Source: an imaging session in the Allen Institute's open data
# Somatostatin cells that murmur through a task and burst at a film

For an hour a mouse watched flashed photographs and licked for water when the picture changed. Sixteen somatostatin-expressing (Sst) inhibitory neurons in its primary visual cortex responded modestly, and some hardly at all. Then a short film was played, with nothing to earn from it. One cell whose favourite photograph raised its fluorescence by 1 to 2% now rose by 250%, and most of its neighbours burst at the same moments.

The task therefore seldom used more than the bottom of these cells' range. Within that range they were far from uniform. Most answered a picture more strongly when it was a repeat than when it had just replaced another. Two did the opposite. And nearly all answered more strongly when the eye had just moved. These are observations from one session in one mouse. Results from other work are marked as such, and the mechanisms offered are inferences.

## The cells and the experiment

Other work has established the outline of the circuit. Sst cells in the upper cortical layers collect excitation from many surrounding pyramidal neurons, through synapses that strengthen during sustained firing. They return inhibition mainly to pyramidal dendrites, and are themselves inhibited by interneurons that express vasoactive intestinal peptide (VIP). They prefer large stimuli (Adesnik et al., 2012, Nature) and high contrast (Millman et al., 2020, eLife). Their activity also grows as a stimulus becomes familiar over days (Hayden et al., 2021, Journal of Neuroscience).

The cells here lay 275 µm deep, roughly in lower layer 2/3, in a patch about 350 by 400 µm. They carried the calcium indicator GCaMP6f and were imaged 31 times a second. Response sizes are given as a percentage of resting fluorescence, which tracks firing but does not count spikes. Ranges in brackets are 95% confidence intervals.

The mouse, a five-month-old male, was in its third session with this set of eight pictures, so they were no longer new but not long familiar. A picture appeared for 250 ms every 750 ms and repeated until another replaced it, typically after 24 flashes. Early licks postponed the change, which required about three seconds without licking. There were 148 changes, and 170 flashes were omitted. Five minutes of grey screen came before and after the task. Ten showings of a 30-second film ended the session.

The mouse was eager and imprecise. It caught 102 of 143 scored changes, with a median delay of 455 ms, but also began licking at 18% of ordinary repeats, and at a third of those late enough to have been a change. It ran for about three quarters of the task and stopped to lick.

## A film drives the cells far harder than the task

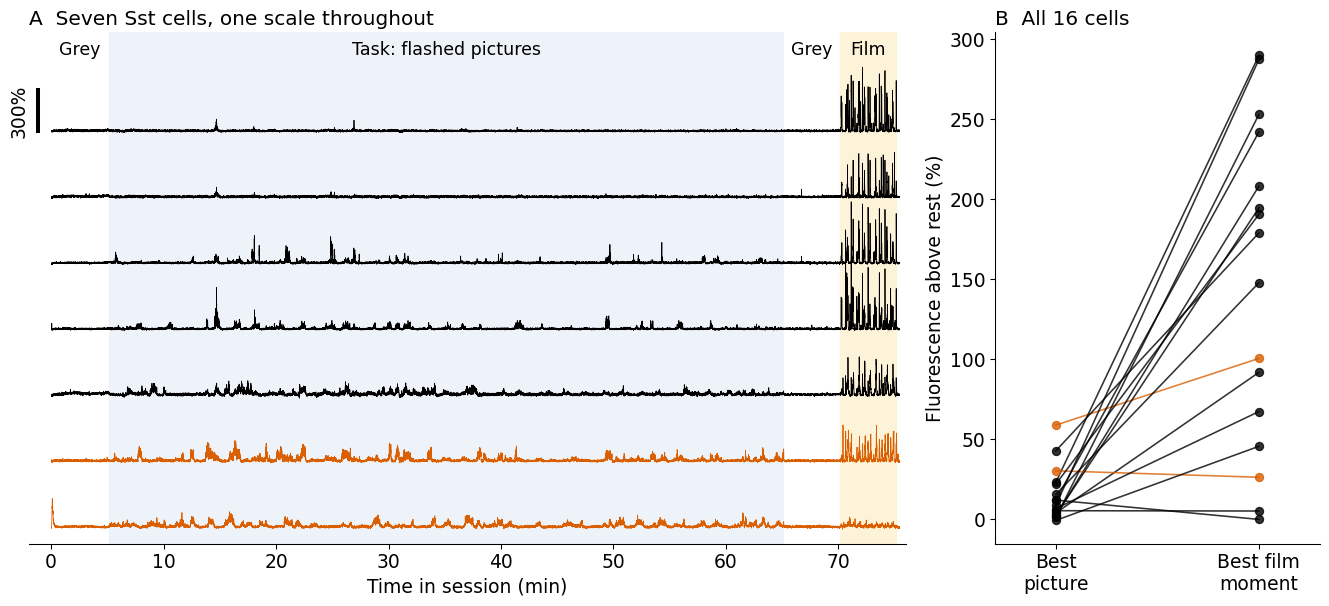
The figure shows seven cells across the session and the best responses of all sixteen. Orange marks the two change-preferring cells described later.

In the median cell, the best picture raised fluorescence 10% above rest and the best moment of the film raised it 163%. Both were chosen on one half of the trials and measured on the other. Twelve of the 16 cells responded at least four times more strongly to the film, although rare bursts in the task approached film size. Averaged over all cells and all moments, fluorescence stood 26% above rest during the film and 3% during the task. On a grey screen, all but one of the cells produced fewer than two detectable calcium events a minute.

The film came last, so a slow change in the animal or the recording is the obvious rival explanation. But activity was still only about 3% in the last five minutes of the task, and the bursts began within seconds of the film starting. They recurred at the same scenes, with correlations between single showings of 0.50 to 0.79 in the 13 cells the film drove strongly. The mouse ran only somewhat faster than in the task, 24 against 19 cm/s. Its pupil was 11% wider than at the end of the task, so arousal may have contributed, but arousal alone would not select scenes. Nor did the bursts come from the surrounding tissue, whose signal was several to many times smaller.

A plausible explanation is the way Sst cells are excited. A moving scene can keep many pyramidal neurons firing for seconds, which suits synapses that strengthen with use. A quarter-second flash may end before that process gets far. This session cannot separate duration from motion, contrast or freedom from the task. The indicator also builds up during sustained firing and exaggerates high rates, so the difference in firing is probably smaller than the difference in light. Even so, several cells that looked nearly unresponsive for an hour were among the most responsive in the field.

## The cells share the film's timing but keep their own preferences

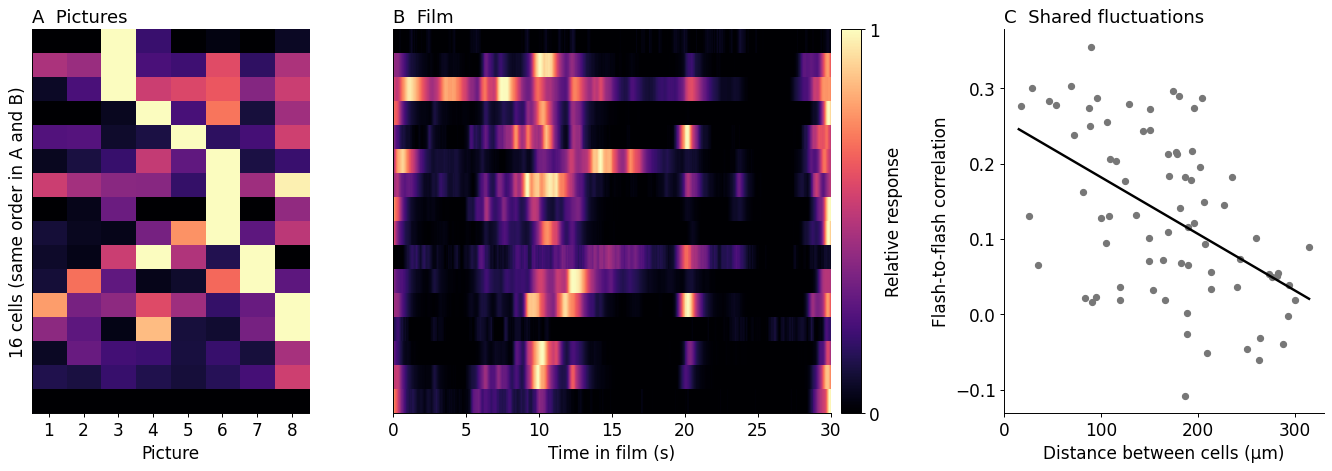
Weak responses were still selective. Thirteen cells had a clear picture response, above 4% for their best picture, and the task results below refer to them. The typical cell gave more than half its best response to only two of the eight pictures. Six different pictures were the favourite of at least one cell. A single flash's pattern across all 16 cells identified the picture 70% of the time in held-out stretches of the task, against 12.5% by chance.

In the film, two scenes recruited nearly everyone. Of the 13 film-driven cells, 11 exceeded half their peak at about 10 seconds and 12 in the final second. Only six did so at 12 seconds and three at 20 seconds. Among the ten cells well driven by both stimuli, film responses correlated by 0.55 on average and picture preferences by 0.13. Much of that gap arose because the cells fell quiet together for about half the film. Their preferences among the four burst scenes correlated by only 0.15, and the pattern across cells identified the scene in 39 of 40 cases. Sharing a taste in pictures did not predict which pairs were most alike in the film.

Distance mattered for the fluctuations in response from one flash to the next. With picture, running, licking and image motion accounted for, cells less than 120 µm apart correlated by 0.18, and cells more than 200 µm apart by 0.06. Shuffling the cells' positions almost never gave so steep a decline (p < 0.001), though it was shallower with the three barely responsive cells included. Neither picture preference nor film response depended reliably on distance. The two closest cells, 17 µm apart, preferred different pictures.

One reading is that neighbouring Sst cells share part of their excitatory input, while each has its own strongest sources. The shared part would set when the group is active, and the private part which cells lead, under strong drive as well as weak.

## Most cells answer a repeat more strongly than a change

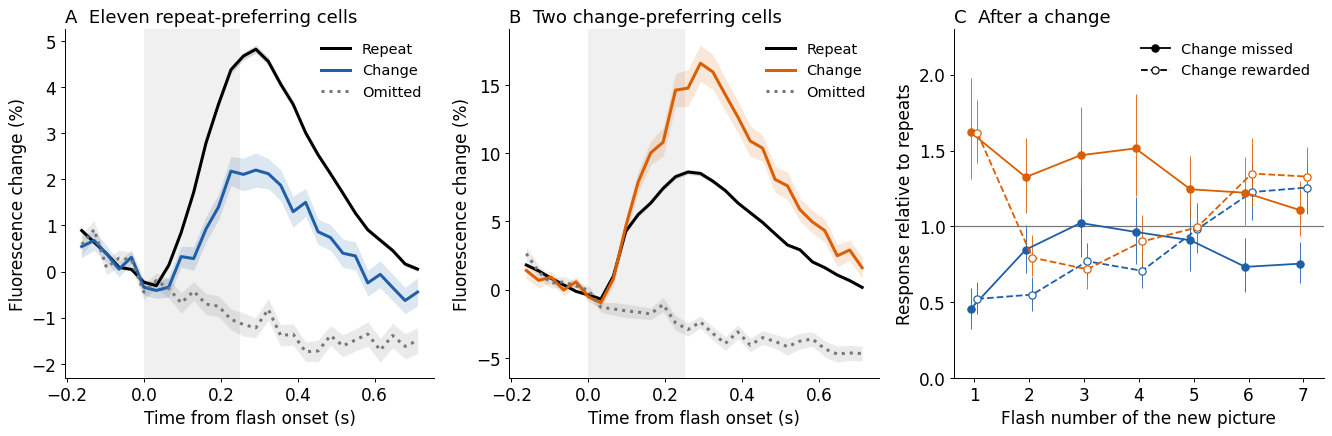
Most visual cortical neurons are known to respond best to a fresh stimulus and to weaken as it repeats. Eleven of the 13 picture-responsive cells leaned the other way, eight of them significantly. When a picture had just replaced another, their pooled response was 0.51 (0.44 to 0.60) of their response to the same picture as an established repeat, meaning its fifth or later flash. The ratio ranged from 0.16 to 0.86 among pictures, and the reduction was present both early and late in the hour.

A halving is probably the upper limit. Responses to repeats were about a quarter above average just after a bout of licking, when changes did not occur. Against repeats equally long after a lick, the ratio was 0.57 (0.46 to 0.69). It rose to about 0.75 if only a little of the surrounding tissue's glow was subtracted from each cell.

A change usually made the mouse stop and lick, but that did not cause the reduction. The ratio was 0.52 for changes the mouse caught and 0.46 for those it missed. On 527 repeats at which it licked by mistake, the ratio was 0.97.

Recovery was quick. After a missed change, the response climbed to 0.85 on the second flash and 1.02 on the third. After a rewarded change it stayed low until about the fifth flash, while the mouse stood and drank. The later sag after misses and overshoot after rewards partly reflect time since licking. For these cells, one or two exposures were enough for a picture to count as a repeat.

A brief fall in Sst output could open pyramidal dendrites to input just when the scene changes. VIP cells are a possible cause, since they inhibit Sst cells and are known to be driven by novel pictures in this task, though not by familiar ones (Garrett et al., 2020, eLife). Alternatively, the particular synapses activated by a picture may remain strengthened until its next flash. Neither VIP cells nor synapses were observed here.

## Two cells favour change

The other two cells responded 1.3 and 2.1 times more strongly to a change than to a repeat, or 1.62 (1.45 to 1.80) together. Their ratio was the same for caught and missed changes. The split was stable: all 13 cells fell on the same side in odd-numbered and even-numbered changes.

The pair differed in other ways too. They reached half their flash response at about 90 and 105 ms, against a median of about 150 ms in the other eleven, although two of those were faster still. They had two of the three largest picture responses, and neither doubled its response in the film. The more extreme cell also became less selective at a change. One picture that evoked 1% as a repeat evoked 14% when it first appeared.

These two look like cells that inherit the ordinary adaptation of their excitatory inputs. Other work has found both depressing and sensitizing Sst cells in this area, with depressing cells in the majority during sustained high-contrast stimulation (Heintz et al., 2022, Nature Communications). Whether the two kinds here are distinct cell types is a guess.

The pair also complicates the idea that a change lifts Sst inhibition. Their responses were large enough that the sum over all 13 cells fell only to 0.81 of its repeat value, or 0.89 (0.79 to 1.01) with time since licking matched. Moreover, the diffuse fluorescence between cell bodies, which should come mostly from Sst axons and dendrites, was 1.38 (1.28 to 1.47) times larger for changes. Those fibres may belong to change-preferring cells outside the imaged plane. A change evidently shifts activity between Sst cells, but total Sst inhibition need not fall.

## The cells register changes whether or not the mouse responds

No cell became significantly more active when an expected flash was omitted. Fluorescence simply continued to decay, so these cells showed no sign of generating the rhythm themselves.

The flash after an omission separated the cells from the animal. The mouse often treated it as a change, licking at 46% of such flashes against 18% of ordinary repeats. The repeat-preferring cells treated it as a repeat, at 0.91 (0.78 to 1.05) of their usual response. So did the change-preferring pair, at 1.03. Whatever holds the memory of the last picture survives 1.25 seconds of grey.

Across single flashes, the pattern over all cells distinguished changes from repeats with a score of 0.79, where 0.5 is chance and 1 is perfect. The cells' average managed only 0.56. The pattern did not detectably predict whether the mouse would catch the change, scoring 0.49. These cells register recent visual history, but with only 41 misses, and some catches probably lucky guesses, a modest link to the decision could have gone unseen.

## Running amplifies visual responses

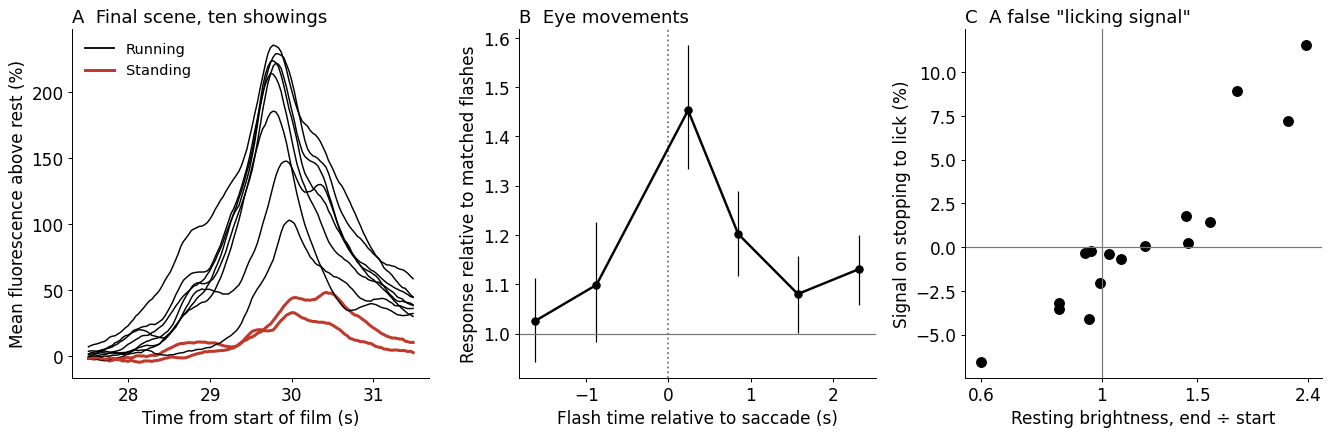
When the mouse stood still, which in the task usually meant it was licking, flash responses were 0.62 of their size during running. In the film, which included only about 40 seconds of standing, responses at matching moments fell to 0.37. The final scene is the clearest case, shown in the left panel. It evoked an average of 145% across the film-driven cells on eight showings when the mouse ran, and about 20% on the two when it stood.

Gaze and pupil size changed along with running, so that one scene cannot tell them apart. Across the whole film, however, running predicted response size and neither gaze nor pupil added to it. In the task, pupil diameter grew by 41% over the hour while flash responses shrank by about a fifth. A wider pupil did not mean more Sst activity.

On a grey screen, running did little to most cells, so here it probably amplified the visual excitation reaching them. Earlier work also found that locomotion's effect on Sst cells depends on visual input, being weak in darkness, but there a grey screen was enough to reveal it (Pakan et al., 2016, eLife).

There were exceptions. The most broadly tuned cell followed running on the grey screen after the task, averaging 24% while the mouse ran and 7% while it stood. It had shown nothing of the kind before the task. Another nearly ignored the film's 20-second scene for seven showings, then answered it on the last three, twice by about 200% with the mouse standing still. Several other cells rose with it. The eye pointed in a different direction on those showings, which may have brought a new feature into their view.

## An eye movement strengthens the next response

The mouse made 531 rapid horizontal eye movements, or saccades, during the task. When one fell in the grey gap just before a repeated picture, the response to that picture was 1.45 (1.34 to 1.59) times larger than usual. The comparison is with flashes matched for picture, running, licking, pupil size, eye position and time in the session, and rests on 214 cases. Twelve of the 13 cells gained at least a quarter.

The middle panel shows the timing. The gain fell to 1.20 by the following flash and was about 1.1 thereafter. The flash before a saccade was enhanced by only about a tenth. Saccades often came as the mouse finished licking and set off again, but the gain was also 1.45 during uninterrupted running. It was alike for the two directions of movement. Saccades on a grey screen moved the median cell by only 0.1%, so the eye movement mainly scaled a visual response.

This is unexpected beside the result on changes. A saccade puts the picture on a different part of the retina, which might have resembled a new picture. Yet it raised the responses of the same cells that a real change weakened.

Other work shows that visual cortex receives a non-visual saccade signal from the pulvinar, a nucleus of the thalamus (Miura and Scanziani, 2022, Nature). In a large survey, Sst cells were the class most often responsive to saccades, at 22% (King et al., 2023, eNeuro). Such a signal could prime the circuit. So could a brief surge of arousal, or a small shift of the picture onto unadapted inputs that leaves its broad layout intact. The session does not decide among these.

## An apparent licking signal is probably movement of the brain

Whenever the mouse stopped to lick, some cells brightened by as much as 12% and others dimmed by as much as 7%. This looks like two opposed classes of Sst cell tracking behaviour. The right panel suggests otherwise.

Over the session, the cells' resting brightness drifted to between 0.6 and 2.4 times its starting value, as expected if the tissue slowly moved through the focal plane. That drift predicted each cell's licking signal with a correlation of 0.93. Cells apparently coming into focus brightened with licking, and cells leaving it dimmed. The 33 stops without licking did not produce this pattern. Most likely licking shifted the brain slightly in depth, and any true licking signal is hidden beneath that shift.

The movement does not account for the other findings. Mistaken licks brought a similar halt without the response to a change, and running strengthened responses in cells drifting in either direction. What remains is a small group of inhibitory neurons whose output depends on which picture is shown, whether it was just seen, and whether the body or the eye is moving, and most of which have far more range than this task called on.

